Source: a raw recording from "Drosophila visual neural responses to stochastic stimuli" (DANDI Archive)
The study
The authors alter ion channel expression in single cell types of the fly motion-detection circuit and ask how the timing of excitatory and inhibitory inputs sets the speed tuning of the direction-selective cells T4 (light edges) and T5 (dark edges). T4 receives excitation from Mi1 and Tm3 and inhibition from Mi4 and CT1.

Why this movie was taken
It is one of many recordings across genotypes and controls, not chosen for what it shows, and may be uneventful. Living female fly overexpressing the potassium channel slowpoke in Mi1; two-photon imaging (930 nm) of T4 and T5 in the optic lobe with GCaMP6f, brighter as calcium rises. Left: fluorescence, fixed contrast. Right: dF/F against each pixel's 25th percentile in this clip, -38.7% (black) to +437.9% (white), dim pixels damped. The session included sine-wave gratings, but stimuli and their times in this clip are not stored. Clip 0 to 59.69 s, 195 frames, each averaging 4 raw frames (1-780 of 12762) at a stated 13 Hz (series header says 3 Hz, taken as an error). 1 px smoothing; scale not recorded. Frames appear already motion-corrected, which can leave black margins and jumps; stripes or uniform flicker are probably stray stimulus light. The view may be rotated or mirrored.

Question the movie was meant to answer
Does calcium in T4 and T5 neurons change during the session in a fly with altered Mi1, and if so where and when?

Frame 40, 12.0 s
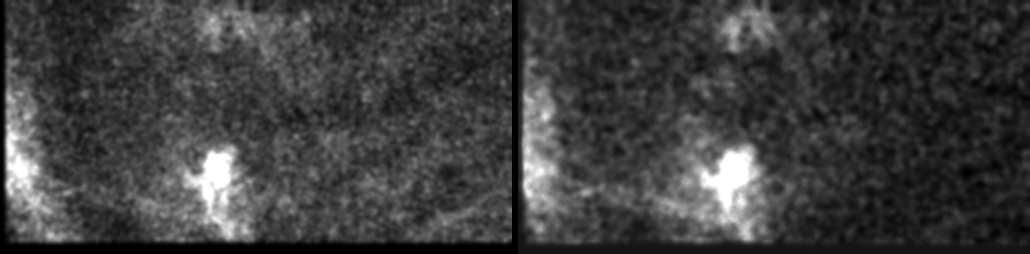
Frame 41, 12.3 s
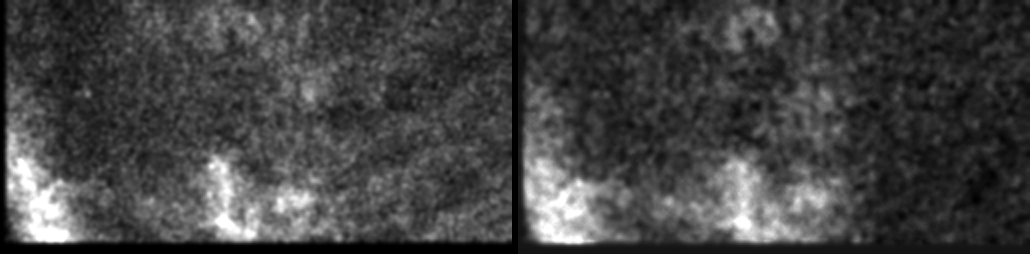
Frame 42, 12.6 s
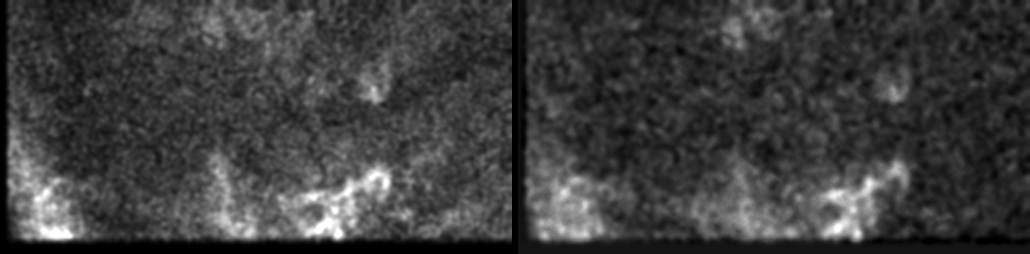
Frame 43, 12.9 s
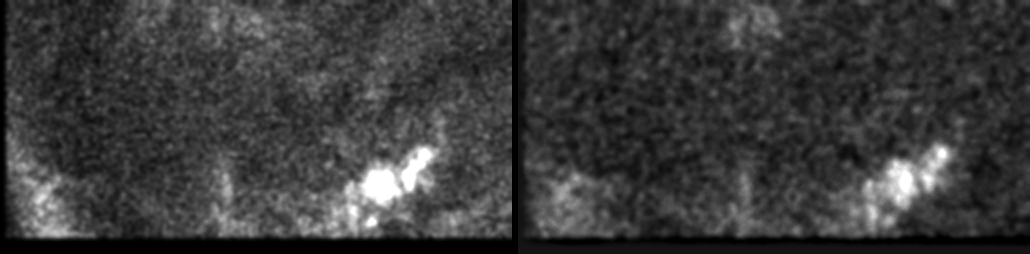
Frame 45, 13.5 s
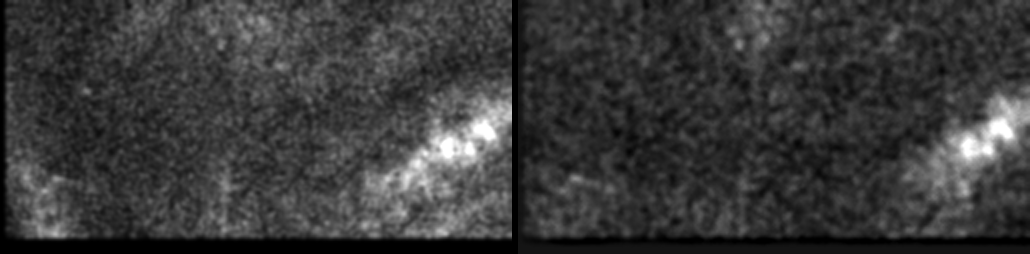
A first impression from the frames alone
The far band responds strongly to both bright sweeps, whichever way they run, and only weakly to the dark ones: it may be T4 dendrites rather than lobula plate terminals. Frames: the far band becomes very bright in the outward sweep with rising light (12.0-12.6 s) and the inward sweep with rising light (34.5-35.1 s). It is only modestly raised around both falling-light sweeps (25.5-27.1 s and near 47.7 s). Its lower end also brightens as light rises at 10.2 and 58.8-59.7 s. The strips beside the oblique gap instead sort by direction and respond to both polarities. Established: T4 dendrites of all four subtypes share medulla layer 10 and prefer light edges, while T4 and T5 terminals share direction-sorted lobula plate layers. Inference: the far band fits medulla layer 10. If so, this plane would show T4 dendrites and mixed terminals together, giving an internal T4 reference that the notes say is missing. Border dF/F is unreliable, so the raw fluorescence well inside the band is the safer evidence.

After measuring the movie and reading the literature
Edge band fits T4 dendrites: light-edge responses, both directions
A strip at the edge of the picture flashes briefly when bright edges sweep either way and peaks much lower when dark edges sweep, in three flies with altered motion circuits, as expected where the input branches of all the light-edge motion cells (T4) lie together, although no anatomical label confirms this.

Three tests this claim needs cannot be run here: an anatomical label, repeated sweeps, and a second motion axis. Neither genetic control movie repeats the finding, perhaps because the band is hardly in view there. What follows rests on three flies, all with a manipulated circuit, and one sweep of each type per fly.

T4 cells receive their inputs in the innermost medulla and send axons across the chiasm to the lobula plate, where T4 and T5 terminals of like direction lie together (PMC7069908; PMC5582866). A plane cutting both places should show a medulla layer that answers light edges in any direction, and lobula plate layers that answer both polarities in one direction.

The far band behaves like the first. Both bright peaks exceed both dark peaks, with little direction preference, in 5 of 5 segments here, 8 of 8 in a CT1 cac RNAi fly and 2 of 2 in a second Mi1-slo fly. Only 29 of 180 responsive squares over the strips pass. In this movie interior boxes rise by 443 and 411 (upper) and 521 and 405 (lower) with bright sweeps, against 136 and 88, and 56 and 89, with dark ones. The flash moves down the band in one bright sweep and up it in the other, here and in the CT1 fly. Image shift predicts slightly negative changes, and stray light is long and diffuse where the flash is brief and confined. Averaging four raw frames blurs the timing but would not favour bright over dark; pooling mixed subtypes can hide direction preference, which is the explanation offered.

Some results speak against a simple reading. In the upper band the dark response is low but lasts 3.4 to 3.7 s, so its summed area matches the bright one. It coincides with a sideways frame shift, and its cause is not settled. In the CT1 fly the upper band also rises between sweeps, at 37-45 s, for an unknown reason. Light-edge responses without direction preference also occur in other medulla cells (PMC13211874).

T4 dendrites in medulla layer 10 remain the best reading, about 85% likely. The response pattern is seen; the neuropil, the sweep polarity and the use of the band as a T4 reference are inferred. The source paper could not be read. The nearest opened account, PMC7069908, already gives the biology; what is left is the identification of a structure in this dataset.

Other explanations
1. A lobula plate layer (about 7%). Against: such layers hold T4 and T5 terminals, so OFF and direction preference should appear, as in the strips. For: a layer tuned to the orthogonal axis could look non-directional to this pair, and the slow OFF signal is unexplained.
2. Image shift or border artefact (under 2% for ON). Against: interior raw signal, shifts at most 5 px, motion regression predicts -2 to -11 units against +400 to +520, and a band with its lower part well inside the frame in rec_15983322. Open for the slow OFF rise: it follows the sideways shift (r = 0.79), yet a quiet-frame regression predicts -5 against +102.
3. Stray stimulus light (under 1%). Against: gap subtracted, flash confined to the band, 0.6 s long and travelling, while stray light stays high for about 10 s.
4. GCaMP in another ON medulla cell such as Mi1 or CT1 (about 4%). Against: same band with different targeted cells. Driver lines are not stored, so not excluded.
5. T5 dendrites in the lobula (under 2%). Against: wrong polarity.

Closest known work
Nearest: PMC7069908 (opened at passages; review describing Maisak et al. 2013): T4 dendrites in medulla layer 10, T4 responds to ON edges with little or no response to OFF, directions sorted by lobula plate layer. Same: polarity and anatomy. Differs: cell-specific drivers rather than a shared plane of a mixed label. Left as new: only that this dataset's plane appears to include the T4 dendrite layer, in 3 of 6 movies.
PMC5582866 (opened at passages): T4 dendrites in the most proximal medulla; direction index by lobula plate layer. Differs: terminals imaged.
PMC6797552 (opened at passages): chiasm anatomy; the medulla to lobula plate projection does not cross. Fits a gap crossed by fibres.
PMC13211874 (opened at passages): C2/C3 respond to ON edges without direction preference, so that signature alone is not unique to T4 dendrites.
PMC10522332 (opened at passages): T4- or T5-dominant regions by edge response.
PMC8769539 (not opened): T4/T5 population maps.

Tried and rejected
- Border or shift artefact for the ON flash: rejected by interior boxes, registration, profiles and regression.
- Stray light: rejected by gap subtraction and travel.
- Raw-data handling: each frame averages 4 raw frames (0.31 s). This blurs the 0.6 s flash and travel times, and clipping lowers ON peaks; neither would favour ON over OFF. Averaging over mixed subtypes in a box can hide direction preference of single cells, and is in fact the proposed explanation. The clip is 780 of 12762 raw frames, so repeats are missing. One plane cannot separate neuropils.
- 'Weak OFF' as a time-summed statement: not upheld for the upper band.
- Motion as the whole cause of the slow OFF rise: not settled.
- Positive control: the same test classes most strip squares as directional or OFF-responsive.
- Genetic controls: corners fail or do not contain the band.
- Source paper text: unavailable.

